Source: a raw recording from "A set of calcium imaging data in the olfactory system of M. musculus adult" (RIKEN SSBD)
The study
In vivo two-photon calcium imaging of the adult mouse olfactory system, from sensory neurons to mitral/tufted cells, comparing activity during nasal airflow and during odors at several dilutions.

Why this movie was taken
It is one recording of many in that collection, not chosen for what it shows. A living, tracheotomized mouse expresses the calcium indicator GCaMP3 (brighter when calcium rises) in olfactory bulb mitral/tufted cells; that these are dendrites in glomeruli is inferred. Odor: ethyl hexanoate 1:100 for 12 s (name and dilution inferred from the file label), with artificial sniffing, one cycle per 0.6 s (inferred). Stimulus times were not recorded; onset near 55 s is an estimate from sampled trials of the series. Both panels show the same 449 x 24 µm strip. Top: fluorescence in gray. Bottom: dF/F against the mean of 48-53 s, blurred by 4 µm: black no change, red +30%, yellow +80%, white +150% or more, blue -25%, cyan -50%. Frames are 0.102 s apart, each the mean of 3 scans, covering 48.0 to 75.8 s of an 81 s recording. Motion and bleaching are not corrected and detector offset is not subtracted.

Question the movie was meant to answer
Does calcium signal in this strip change around the odor exposure and the sniff cycles, and if so where, when and in which direction?

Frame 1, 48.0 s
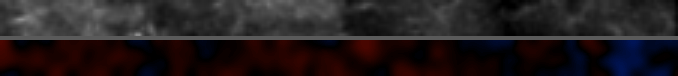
Mitral and tufted cells, the output neurons of the olfactory bulb, are at rest between odors here, with calcium near its own average rather than in a strong response. The strip probably crosses their dendritic tufts in several neighbouring glomeruli, seen as hazy GCaMP3-bright patches separated by dimmer gaps. In the mouse, each glomerulus collects axons from sensory neurons expressing one odorant receptor type. Those axons release glutamate onto the tufts, directly and through external tufted cells, and depolarization opens calcium channels, so GCaMP3 brightens. Periglomerular and granule cells supply inhibition, which can hold calcium below its resting level. Sensory neurons also respond to airflow pressure, so sniffing alone can pace the tufts.

Because the mouse is tracheotomized, nasal airflow is set separately from breathing, probably at one sniff per 0.6 s. Ethyl hexanoate, expected near 55 s, should test which tufts are excited, which are suppressed, and whether sniff-locked signals change.

Now, most of the strip sits slightly above its own 48–53 s mean, by about 3%, while tufts near one dim end sit about 5% below it, a tenth in places. This could be one phase of a sniff cycle or spontaneous activity, but small tissue shifts and noise in dim areas could do the same; one frame cannot decide.

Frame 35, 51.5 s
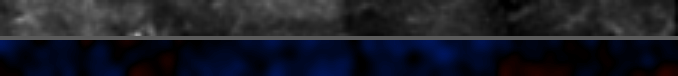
The mitral and tufted cells rest between odors, but the sniff paces their tufts. From 48.0 to 51.5 s calcium rises and falls about six times, once per 0.6 s, almost in step along the whole strip. Each swing is small, about 10% from trough to peak in most territories and nearly 20% toward the dim end. The period matches the presumed artificial sniff. In other work, inhaled air activates mechanically sensitive sensory neurons and drives rhythmic bulb activity without odor [PMC5179112], so this is probably airflow-driven glutamate release reaching many glomeruli together. Sideways tissue movement is only about 0.1 µm, but slight pulsing in depth could add to a ripple this uniform.

Against that rhythm, single glomeruli differ little. Tufts just past mid-strip peak higher than their neighbours at 48.7 s, about 10% against 3–5%, and their calcium averaged over a sniff drifts to about 5% below the mean by 51.0 s. Such small differences could come from glomerulus-specific input or excitability. Odor is not expected yet, so these sniff-sized swings are the baseline an odor response must exceed.

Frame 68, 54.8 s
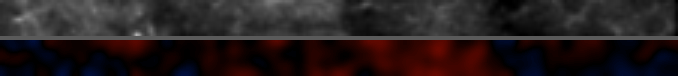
The mitral and tufted cells keep following the sniff for another five or six cycles, with no lasting lull. Averaged over each sniff, every territory stays within about 7% of its mean, while within a cycle the tufts dip and recover together: those toward the dim end go from about 14% below their mean at 53.1 s to 10% above it at 53.5 s. A swing that fast and widespread fits rhythmic, airflow-driven excitation, with slight tissue pulsing still possible, rather than a sustained period of shared inhibition or weak drive.

The last shared peak comes at about 54.6 s, when tufts across the strip reach 5–11% above their mean. By 54.8 s most have fallen back to within about 2%, but tufts just past mid-strip are at about 8% and out of step with the rest. This could be the first odor-driven glutamate release, but the same territory stood about as high at 48.7 and 53.0 s, so ordinary resting variation remains equally plausible.

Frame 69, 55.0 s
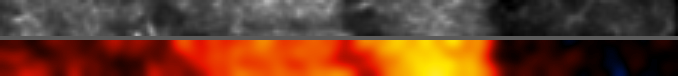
The mitral and tufted cells now respond abruptly, most likely to the arriving ethyl hexanoate. Within 0.1 s, tufts just past mid-strip jump from about 8% to 65% above their mean, nearly 80% at their core, and those in the neighbouring mid-strip territory go from about 2% to 40%. Both far exceed the resting swing of roughly 10% per sniff. The rise starts about 0.2 s after the last shared sniff peak, when the next peak is not yet due. In three other trials at this site it starts at the same point of the sniff cycle, although clock times differ by up to 0.35 s. That fits odor entering with one particular sniff.

A less active band separates the two territories, each roughly 80–110 µm wide, as expected for two glomeruli with differently sensitive receptors. Such a fast rise fits a synchronous volley of sensory glutamate, probably amplified by external tufted cells. Beyond the dim gap, tufts are still within about 4% of baseline, so the signal is not a global brightness change; their glomerulus may receive weaker or later input. The rise of about 12% toward the opposite end could be modest drive or out-of-focus light.

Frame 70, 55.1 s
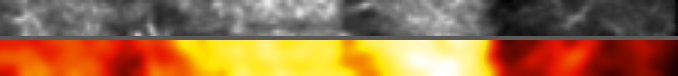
The mitral and tufted cells are still being driven hard, and excitation now reaches more of the strip. In 0.1 s, tufts just past mid-strip climb to about 90–145% above their mean and the mid-strip territory more than doubles its increase to about 65–105%, narrowing its lag, which is only about 30–50 ms. Continued glutamate release and recurrent excitation probably sustain the rise, although GCaMP3's slow kinetics also delay and smooth it. The band between these territories still lags, so they remain distinguishable as probable separate glomeruli.

Tufts toward the opposite end reach roughly 30–50%. Beyond the dim gap, tufts also rise, to about 25–45% along an oblique streak near a visible process and about 15% toward the extreme end. This region probably receives weaker or later drive, about one frame behind. The streak's rise is several times its resting sniff swing, so scattered light or slight movement could contribute but resting variation cannot account for it. All this fits within one presumed sniff, so persistence remains untested.

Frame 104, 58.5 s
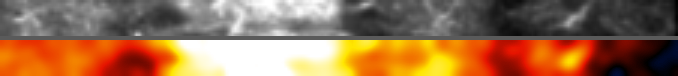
The mitral and tufted cells hold their excitation across about six sniffs, so a single burst no longer explains it and an ethyl hexanoate response is the best reading. By 55.7 s both strong territories pass 150%; the unclipped fluorescence suggests peaks near 200% just past mid-strip and 175–180% in mid-strip. They then part ways. The leading tufts fade from about 56.8 s to roughly 55% by 58.5 s, while mid-strip tufts ease only to about 135–140%. Small sniff peaks continue on the falling slope, so the fade reflects weakening drive to that glomerulus rather than GCaMP3 decay alone. Receptor adaptation, synaptic depression or local inhibition could weaken it.

Sniff-locked signals change too. Tufts toward the opposite end and around the oblique process now swing by about 20% per sniff, twice or less than twice their resting swing, and peak about 0.12 s earlier in the cycle than before. The fading tufts peak more than 0.2 s out of step with them. Different odor latencies or odor-driven inhibition could shift the timing; movement shared by the strip could not set its parts against each other.

Averaged over a sniff, the opposite end relaxes from about 75% to 60%. The oblique process holds near 75% and is probably an active dendrite. Tufts at the extreme end average about 15–20%.

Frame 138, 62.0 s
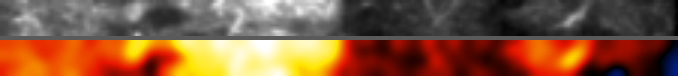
The mitral and tufted cells no longer share one response or one rhythm: the odor is presumably still flowing, yet each territory follows its own course. Averaged over a sniff, tufts just past mid-strip, the first to respond, fall from about 55% to 15% above their mean, while the adjoining mid-strip tufts decline from about 135% to 110%. Such a sharp border argues against odor loss, bleaching or focus drift as the main cause. In other work, imaged glutamate input adapts strongly in some glomeruli and persists in others, more often adapting at higher concentration [PMC8059884], so reduced sensory input is one likely cause here; growing inhibition is another.

Every sniff still shows, about 20% peak to peak toward the opposite end and around the oblique process and 10–15% in the two strong territories. The two groups peak at different moments, more than 0.2 s apart in the 0.6 s cycle, so odor has split what was a nearly common resting rhythm.

From 59.5 to 61.4 s, a spot about 10 µm wide beside the dark oval brightens from roughly 40% to 95% at its core and only begins to slip at the end. It hardly follows the sniff. Its cell-body size suggests a late-recruited soma, perhaps a juxtaglomerular tufted cell. Neighbouring structures keep their form, which makes a focus change less likely.

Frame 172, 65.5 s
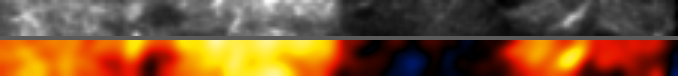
The mitral and tufted cells keep diverging while the odor is presumably still flowing. Tufts just past mid-strip, the first to respond, come close to their resting level: averaged over a sniff they fall from about 15% to 5% above their mean, touching it only at sniff troughs, with a few patches slightly below. Adaptation or synaptic depression could explain the loss of odor drive; the territory as a whole is not suppressed.

Adjoining mid-strip tufts ease more slowly, from about 110% to 93%, and their sniff swing grows to about 23%. Their glomerulus therefore still receives a strong volley with each sniff, and as the sustained calcium subsides GCaMP3 can follow the separate volleys better. They still peak more than 0.2 s out of step with the tufts at the opposite end and around the oblique process. Those two territories hold near 50–55% and 75%, with swings of about 20%. Tufts at the extreme end average 15–20% and move between about 7% and 30% within each sniff, so their ups and downs are sniff-locked rather than a trend.

The spot beside the dark oval falls to about 35% at its core by 64.5 s and recovers to roughly 80% by 65.5 s, while structures around it stay in focus. Such slow waves, several sniffs long, suggest intermittent firing of one cell.

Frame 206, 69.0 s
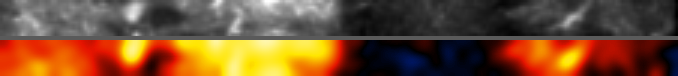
The mitral and tufted cells change together but in opposite directions at 66.7 s, about 12 s after the first response, so this is probably where the odor ends. Mid-strip tufts, at a sniff trough of about 72%, climb to 113% by 67.4 s without their usual next dip, then decline to about 87% averaged over a sniff. Tufts just past mid-strip rise with them, from about 2% to 11%, and are back at baseline by 69.0 s. Meanwhile tufts toward the opposite end drop from about 48% to 37%, those at the extreme end from about 19% to 5%, and the oblique process from about 70% to 60%. The sniff swings toward the opposite end fall by about half.

Loss of odor could do both: glomeruli losing excitation fall at once, while mid-strip cells may be released from inhibition before their own drive wanes. Three other trials at this site show the same opposed steps within about 0.3 s of this time, so chance spontaneous activity is unlikely. The mid-strip signal then outlasts what GCaMP3 decay alone would readily explain, so lingering odor or continued firing is likely.

The spot beside the dark oval reaches 110–120% at its core by 66.5 s and stays there, passing through the transition with no visible step.

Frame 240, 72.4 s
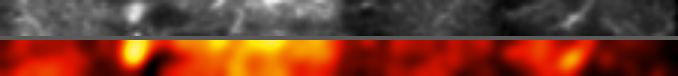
The mitral and tufted cells are losing odor drive: the territories that stayed excited wind down, and the early-fading one begins to revive. Averaged over a sniff, mid-strip tufts fall steadily from about 87% to 52% above their mean, with no plateau. Tufts toward the opposite end ease from about 38% to 28%, while the oblique process slips only slightly, to just under 60%. A decline over several seconds is slower than GCaMP3 decay alone, so odor probably clears gradually or firing outlasts it.

Tufts just past mid-strip sit at baseline until about 70 s, creep to 5–8%, and at 72.3 s give a larger sniff peak of about 23%. This recovery makes bleaching an unlikely cause of their earlier fade. Returning airflow-driven input, as adaptation or inhibition wanes, could explain a signal that comes in sniff-sized pulses.

The sniff rhythm has only partly reset. Tufts toward the opposite end and around the oblique process again peak close to their resting phase, but mid-strip tufts and those just past it remain about 0.2–0.27 s out of step with their own resting rhythm. The change in timing therefore outlasts the presumed odor in the strongly driven glomeruli.

The spot beside the dark oval stays near 110–118% at its core, so it follows its own course rather than its neighbours'.

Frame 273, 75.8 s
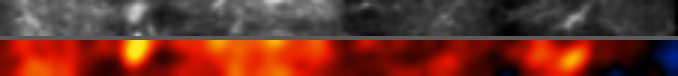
The mitral and tufted cells are still winding down unevenly, and the early-fading glomerulus now follows each sniff more strongly than any other. Averaged over a sniff, mid-strip tufts fall from about 52% to 40% above their mean, still raised roughly 9 s after the probable odor end. Lingering odor or continued firing probably sustains them.

Tufts just past mid-strip average about 20–25% from 73.4 s and swing each sniff between about 14% and 35%, around 17% per cycle and larger than their resting 10%. The last frame catches a trough, not an end to the recovery. Their peaks remain about 0.25 s away from their resting phase. Airflow-driven input may be recovering from adaptation, or reaching cells made more excitable after inhibition; three other trials at this site show the same return from about 72 s, so a chance spontaneous burst is unlikely.

The spot beside the dark oval dips from about 113% to 54% at its core by 74.7 s, then regains roughly 90%, again independently of its neighbours. The oblique process holds near 58% and the opposite end near 25%. Tufts at the extreme end average about 10% above baseline, with only the dim edge of the strip slightly below it, so they show no suppression.

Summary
Mitral and tufted cells receive sensory glutamate in glomeruli, each normally serving one receptor type, while local interneurons restrain them. GCaMP3 reports the resulting calcium in their probable dendrites. From 48 to 54.8 s, tufts along the strip rose and fell by about 10–20% with each 0.6 s sniff, nearly in step. At 54.9 s, tufts just past mid-strip rose abruptly, with the adjoining mid-strip tufts 30–50 ms behind. Both exceeded 150% by 55.7 s, most likely driven by ethyl hexanoate, and the sniff rhythm split into groups peaking at different moments.

The territories then diverged. The leading tufts faded from about 56.8 s and neared baseline by 65.5 s, probably through adaptation, synaptic depression or inhibition. Mid-strip tufts stayed strongly active, and an oblique process, probably a dendrite, held near 75%. At 66.7 s, 12 s after onset, mid-strip calcium rose briefly while the flanking territories fell, probably marking odor end. Mid-strip calcium then declined steadily but remained about 40% raised at 75.8 s, while the early-fading tufts regained sniff-locked signals from about 72 s.

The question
Yes, with the cause of the rise inferred. Calcium rises at 54.9 s, far beyond the resting sniff swings; the frames at 48.0, 54.8 and 55.0 s show this change. The rise is strongest in two territories, at and just past mid-strip (about 175–200%), and weaker toward the opposite end and around the oblique process. The frames at 58.5, 69.0 and 75.8 s show different time courses. No territory falls clearly below its resting level, so odor suppression is not established.

Sniff-locked signals are present throughout, at one cycle per 0.6 s. Before odor all territories peak nearly together. During odor, the opposite end swings about twice as much and, with the oblique process and the extreme end, peaks about 0.12 s earlier, while the two strong territories shift by about 0.26 s, leaving the groups more than 0.2 s out of step. After 67 s the flanks return close to their resting phase, but the strong territories do not by 75.8 s. Slight movement in depth may add to the resting ripple, but cannot explain opposed shifts. Stimulus times were not recorded, but three other trials at this site begin at the same sniff phase and change again about 12 s later, which makes odor the likely cause.

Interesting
1. Odor splits a rhythm that all territories shared at rest, and the strongly driven glomeruli keep their altered timing for at least 9 s after the probable odor end. Different response latencies or inhibition could explain this. I am confident of the shift, which recurs in three other trials, but unsure of its cause. Recording airflow while imaging sensory axons and tufts together, with and without GABA receptor blockers, would help separate these explanations.

2. The first territory to respond also fades first, then from about 72 s pulses with each sniff up to 35%, more strongly than at rest. Adaptation that recovers, or rebound from inhibition, could explain this. I am confident of the time course, which recurs in the other trials, but not of its cause. Varying odor duration and concentration would show whether the return follows odor end.

3. A 10 µm spot beside the dark oval brightens from 59.5 s, then waxes and wanes over several seconds, independently of its neighbours and almost without sniff locking. It is probably a cell body with its own slow firing pattern. I am fairly sure it is cellular, since structures around it stay in focus and it also waxes and wanes, at different times, in the other trials. Volumetric imaging with a structural marker would test this.

